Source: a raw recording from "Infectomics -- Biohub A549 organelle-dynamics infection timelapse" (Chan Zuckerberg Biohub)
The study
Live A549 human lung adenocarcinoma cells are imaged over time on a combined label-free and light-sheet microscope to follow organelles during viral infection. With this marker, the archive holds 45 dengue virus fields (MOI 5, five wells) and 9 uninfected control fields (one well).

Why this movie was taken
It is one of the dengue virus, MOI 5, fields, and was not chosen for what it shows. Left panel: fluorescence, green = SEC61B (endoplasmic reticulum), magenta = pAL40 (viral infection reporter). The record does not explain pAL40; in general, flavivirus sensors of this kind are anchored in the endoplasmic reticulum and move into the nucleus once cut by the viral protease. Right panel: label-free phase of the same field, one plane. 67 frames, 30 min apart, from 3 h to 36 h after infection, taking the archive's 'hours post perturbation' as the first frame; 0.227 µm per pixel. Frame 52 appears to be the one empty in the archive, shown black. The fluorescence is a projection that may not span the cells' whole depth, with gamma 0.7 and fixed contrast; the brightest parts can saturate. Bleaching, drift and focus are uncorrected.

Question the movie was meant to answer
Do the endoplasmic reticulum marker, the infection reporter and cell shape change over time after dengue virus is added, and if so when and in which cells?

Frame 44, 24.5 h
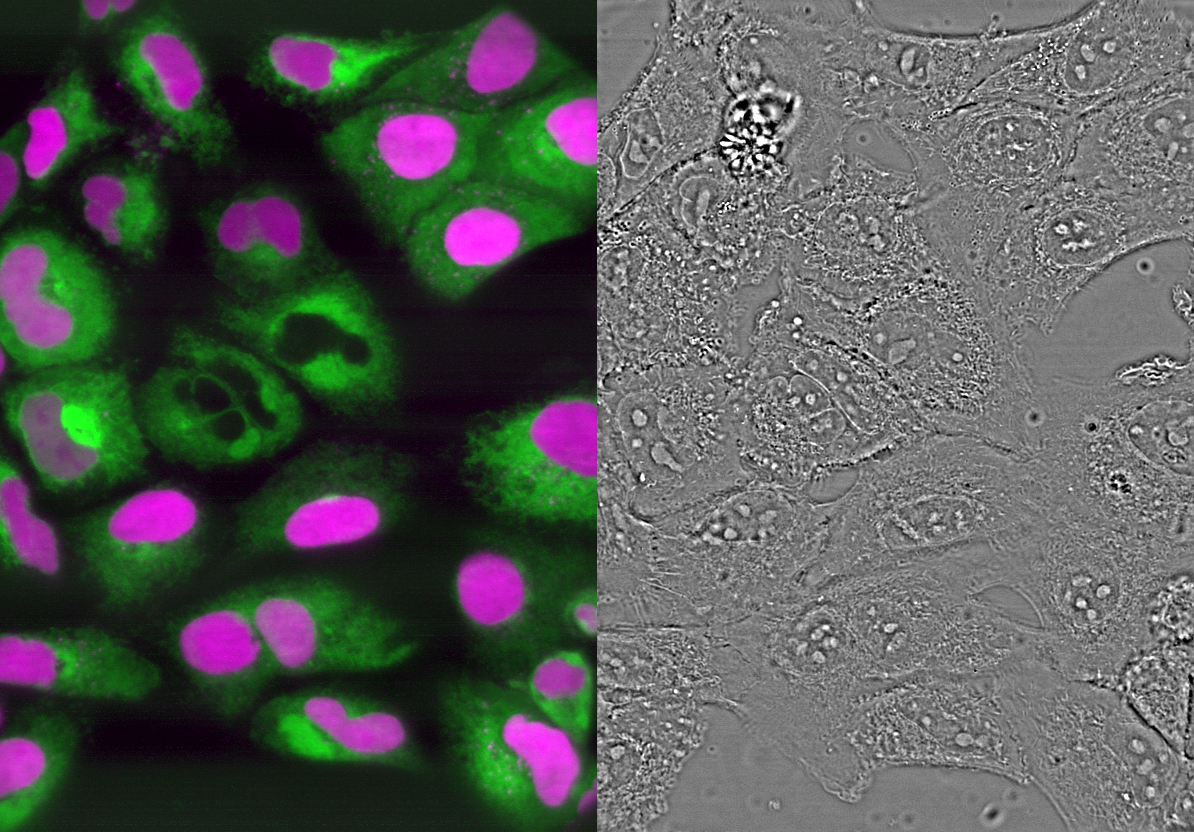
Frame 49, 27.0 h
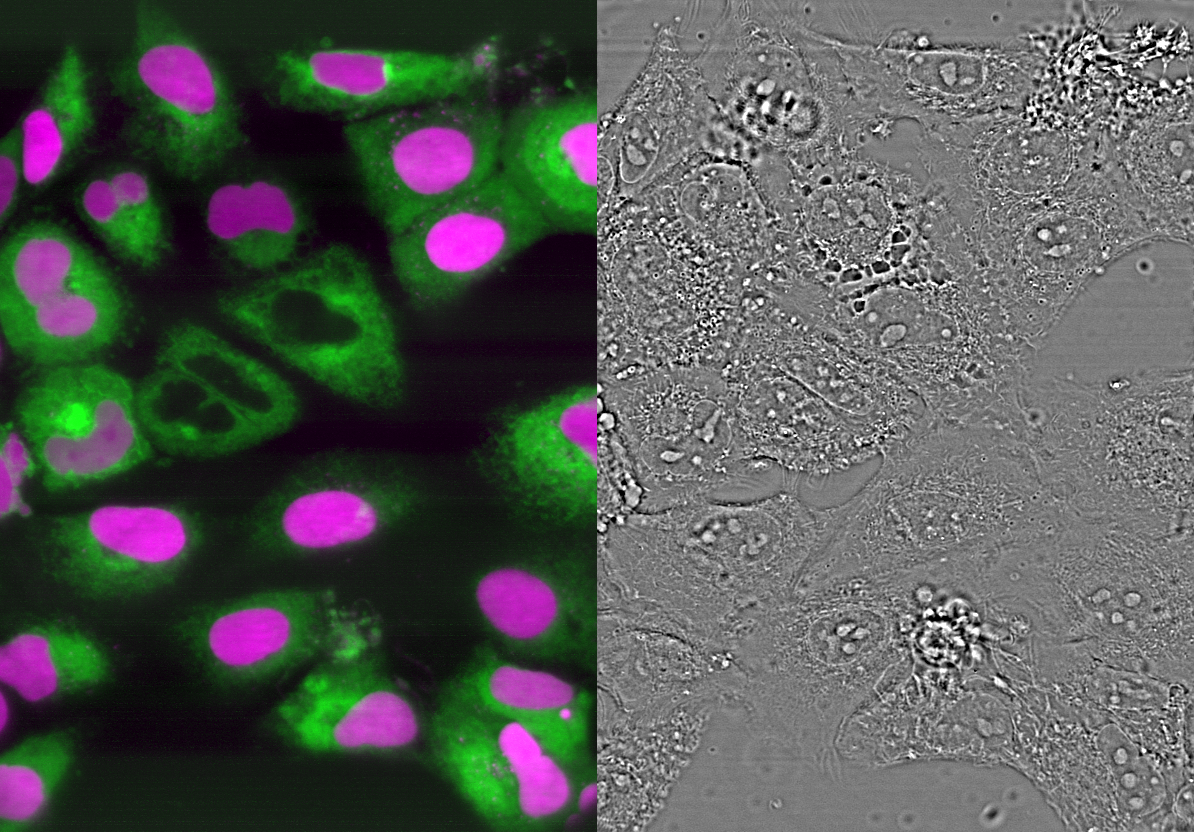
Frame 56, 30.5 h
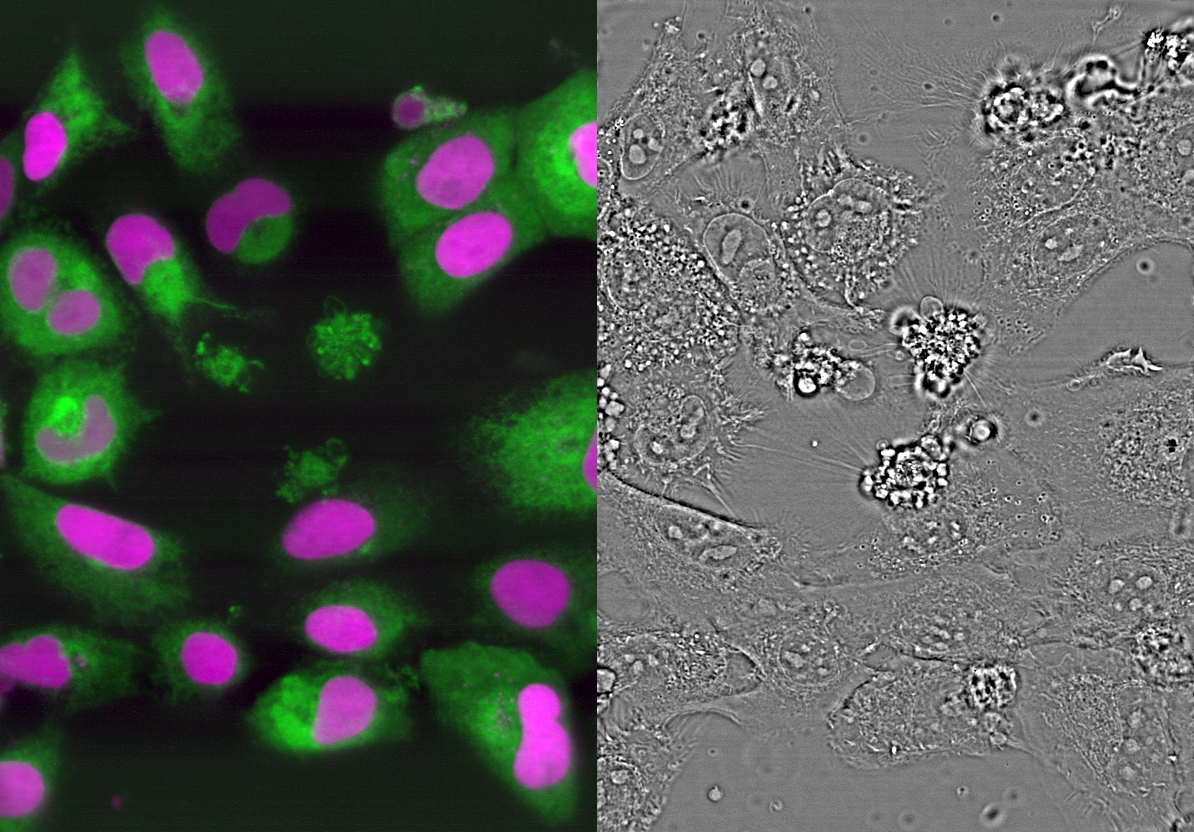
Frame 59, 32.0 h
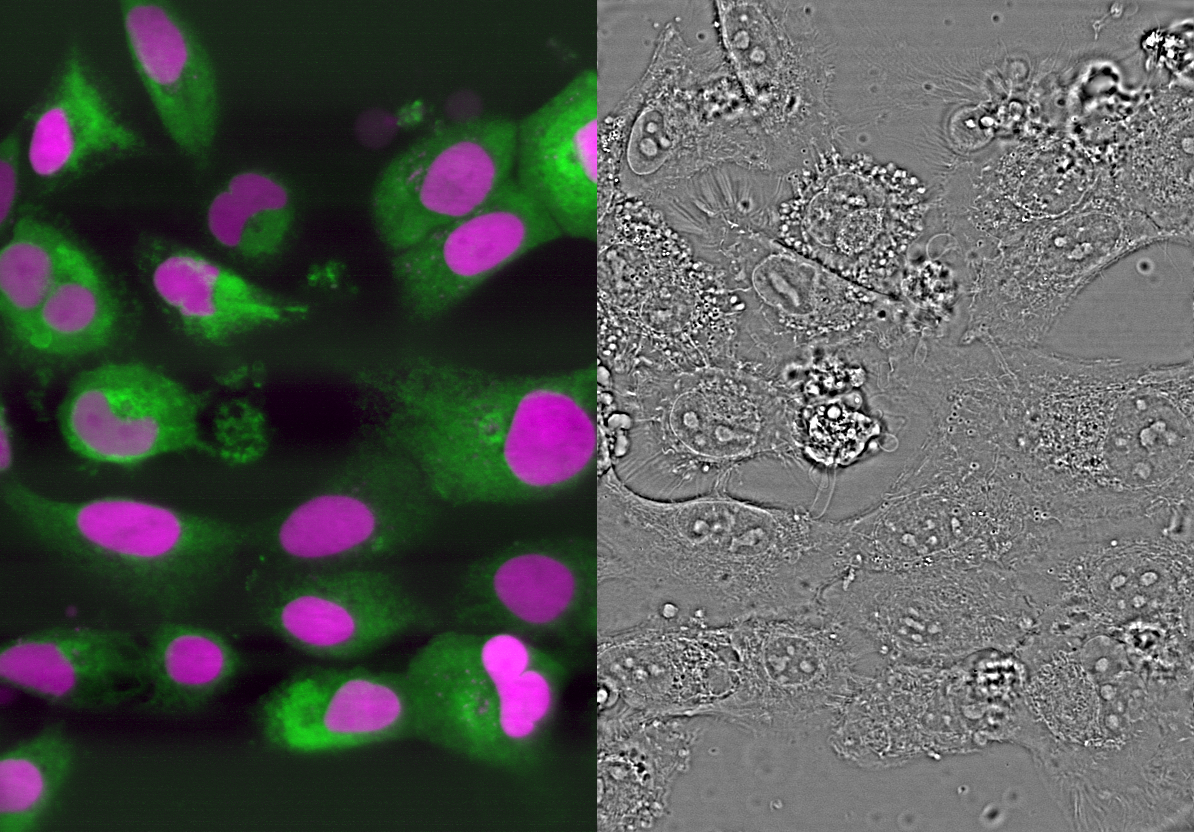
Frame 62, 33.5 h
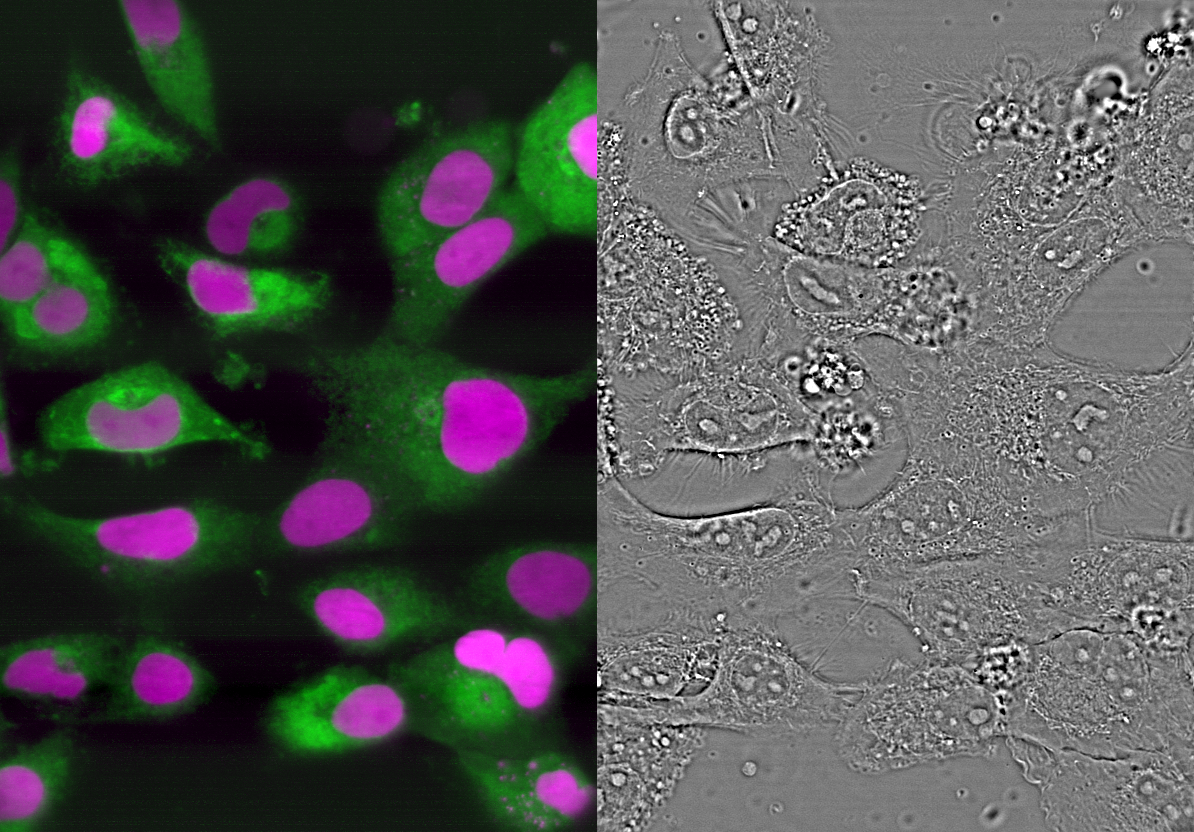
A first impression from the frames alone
Every reporter-poor cell dies, two neighbours within the same 30 min, while many reporter-bearing cells survive. Seen: one left daughter blebs by 28.0 h. Its sister and the right cell are both spread at 30.0 h and both collapsed at 30.5 h, when an upper-right reporter-positive cell also blebs. All three tracked reporter-poor cells are dead by 30.5 h, while many reporter-positive cells reach 36 h. Inference: the pAL40 construct may slow disease, for example as a decoy protease substrate. These cells may instead be a more sensitive subclone, or death may pass between touching cells. If reporter expression protects, the sensor biases measured cytotoxicity. The sample is three related or adjacent cells, so this is only a lead.

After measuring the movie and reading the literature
Cells lacking the virus sensor can survive elsewhere
In one dengue-infected field all three tracked human lung cells that lacked the virus sensor died, two of them within the same half hour, but in a second well three of four such cells were still intact at the end, so these movies do not show that the sensor protects cells.

What is missing comes first. No stain shows whether sensor-free cells were infected, no parental line was filmed, and a label-shuffled neighbour test across fields was not run. The one decisive test available, survival of sensor-poor cells in another dengue field, came out against the claim: 3 of 4 are intact at 36 h.

Seen. Two cells near the centre of this field carry the ER marker but almost no virus sensor: at 3 h their sensor-to-ER ratio is about 0.09, against 0.77-0.90 in ordinary neighbours. The left one divides near 20.5-21.5 h. One daughter blebs at 28.0 h. The other and the right cell are flat at 30.0 h and both collapsed at 30.5 h, in fluorescence and phase. So 3 of 3 tracked sensor-poor cells die. The upper-right sensor-positive cell said to die with them is already retracting at 30.0 h.

The interpretation is not supported. At least five sensor-positive cells in this field die too, from 23.5 h; no collapse was seen in the viewed frames of one uninfected field. In well B3, sensor-poor cells have even lower ratios, about 0.04. One divides; both daughters and a third cell at the edge remain spread with intact nuclei at 36 h. A sensor-positive neighbour dies by frame 61 and they outlive it. Three further dengue wells contain practically no sensor-poor cells.

The shared half hour is weak evidence. If eight deaths fall evenly over 25 intervals, some touching pair among the three shares a frame 12% of the time; for the single pair chosen afterwards it is 4%.

Measurements against my reading: B4 alone gives 3/3 against about 5/25, p=0.017; pooled with B3, 3/7 against 6/45 by 30.5 h, p=0.09, and 4/7 against 7/45 by 36 h, p=0.03. The fourth B3 cell collapses in the last frames. These are unblinded hand counts on related cells with approximate denominators, and B3 sensor-positive deaths may be undercounted, so I treat them as a hint.

Projection does not readily explain the result: the collapse is independent in single-plane phase, and marker and sensor share one projection. Choosing one clump and one half hour could have produced the impression.

The nearest paper I opened, PMC9640912, uses the same sensor principle; I found no survival comparison in it. That infected cells die is established. What remains is an untested possibility that sensor-free cells die slightly sooner; cause and mechanism are not addressed by these movies.

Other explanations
1) Reporter protects, for example as a decoy substrate: about 6%. For: 3/3 dead in B4 and the pooled excess. Against: 3 of 4 B3 poor cells survive; reporter-positive cells die first in B4. 2) Reporter-poor cells are a subclone of different susceptibility: about 12%. For: reporter absence persists through division in both wells. Against: opposite outcomes in the two wells. 3) Death passes between touching cells: about 12%. For: three touching cells die over 2.5 h; 4% for the chosen pair. Against: daughter 1's death precedes the pair by five frames; a B3 poor cell outlives its dying neighbour by 3 h to the end of the movie (frames 61-67); 11.8% for any touching pair. A label-shuffled test was not run. 4) Limit on all of these: surviving B3 poor cells, or the B4 cells, may be uninfected; without a sensor this cannot be read. Perinuclear ER compaction in both sets is not a validated mark of infection. 5) Imaging artefact: very unlikely. The fluorescence projection may miss part of a cell's depth, so 'reporter-poor' could in principle be a missed layer, but ER and reporter come from the same projection, the lack lasts the whole movie, and the collapse appears separately in single-plane phase with lasting debris. Fixed contrast and gamma do not explain a tenfold ratio difference (0% saturated pixels in these cells). Excerpting matters more: two cells and one half hour were picked out afterwards.

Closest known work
PMC9640912 (opened, passages read) is the nearest: FlavER, an ER-anchored protein with an NLS freed by the dengue protease, time-lapse with nuclear signal from about 8 h. Same: sensor principle and ER marker. Differs: a text search for cytopathic, viability, survival, apoptosis and untransfected gave no match, so no death comparison between sensor-bearing and sensor-free cells was found. Left as new: only an unproven hint of such a difference. Not opened, abstracts only: PMC5697845 (Cre-based dengue protease sensor); PMC12336820 (protease reporter); PMC8024479 (review of apoptosis in flavivirus infection, the basis with established knowledge for calling the deaths ordinary); PMC6303304 (sister-cell correlations under a drug, not a virus); PMC11166935 (label-free single-cell imaging to death in SARS-CoV-2).

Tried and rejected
Automatic death detection by local phase variance at two thresholds and window sizes: it flagged known deaths (frames 51 and 56) but also many living granular cells, mitoses and edges, so deaths were tallied by eye, unblinded. First disc sampling of reporter level hit nuclei or background in some cells (giving 0.24 and 1.44 for cells that are reporter-poor) and was replaced by ER-masked ratios. The brightness dip in the control at frame 56 is an imaging fault in that movie. Cells in A3 and B2 that keep reporter in the cytoplasm are reporter-positive with uncleaved sensor, so not used. B3 cell at the left edge is cut by the frame, so its identity between frames 1 and 67 is likely but not certain, and the fourth B3 cell enters from outside and may be a relative.

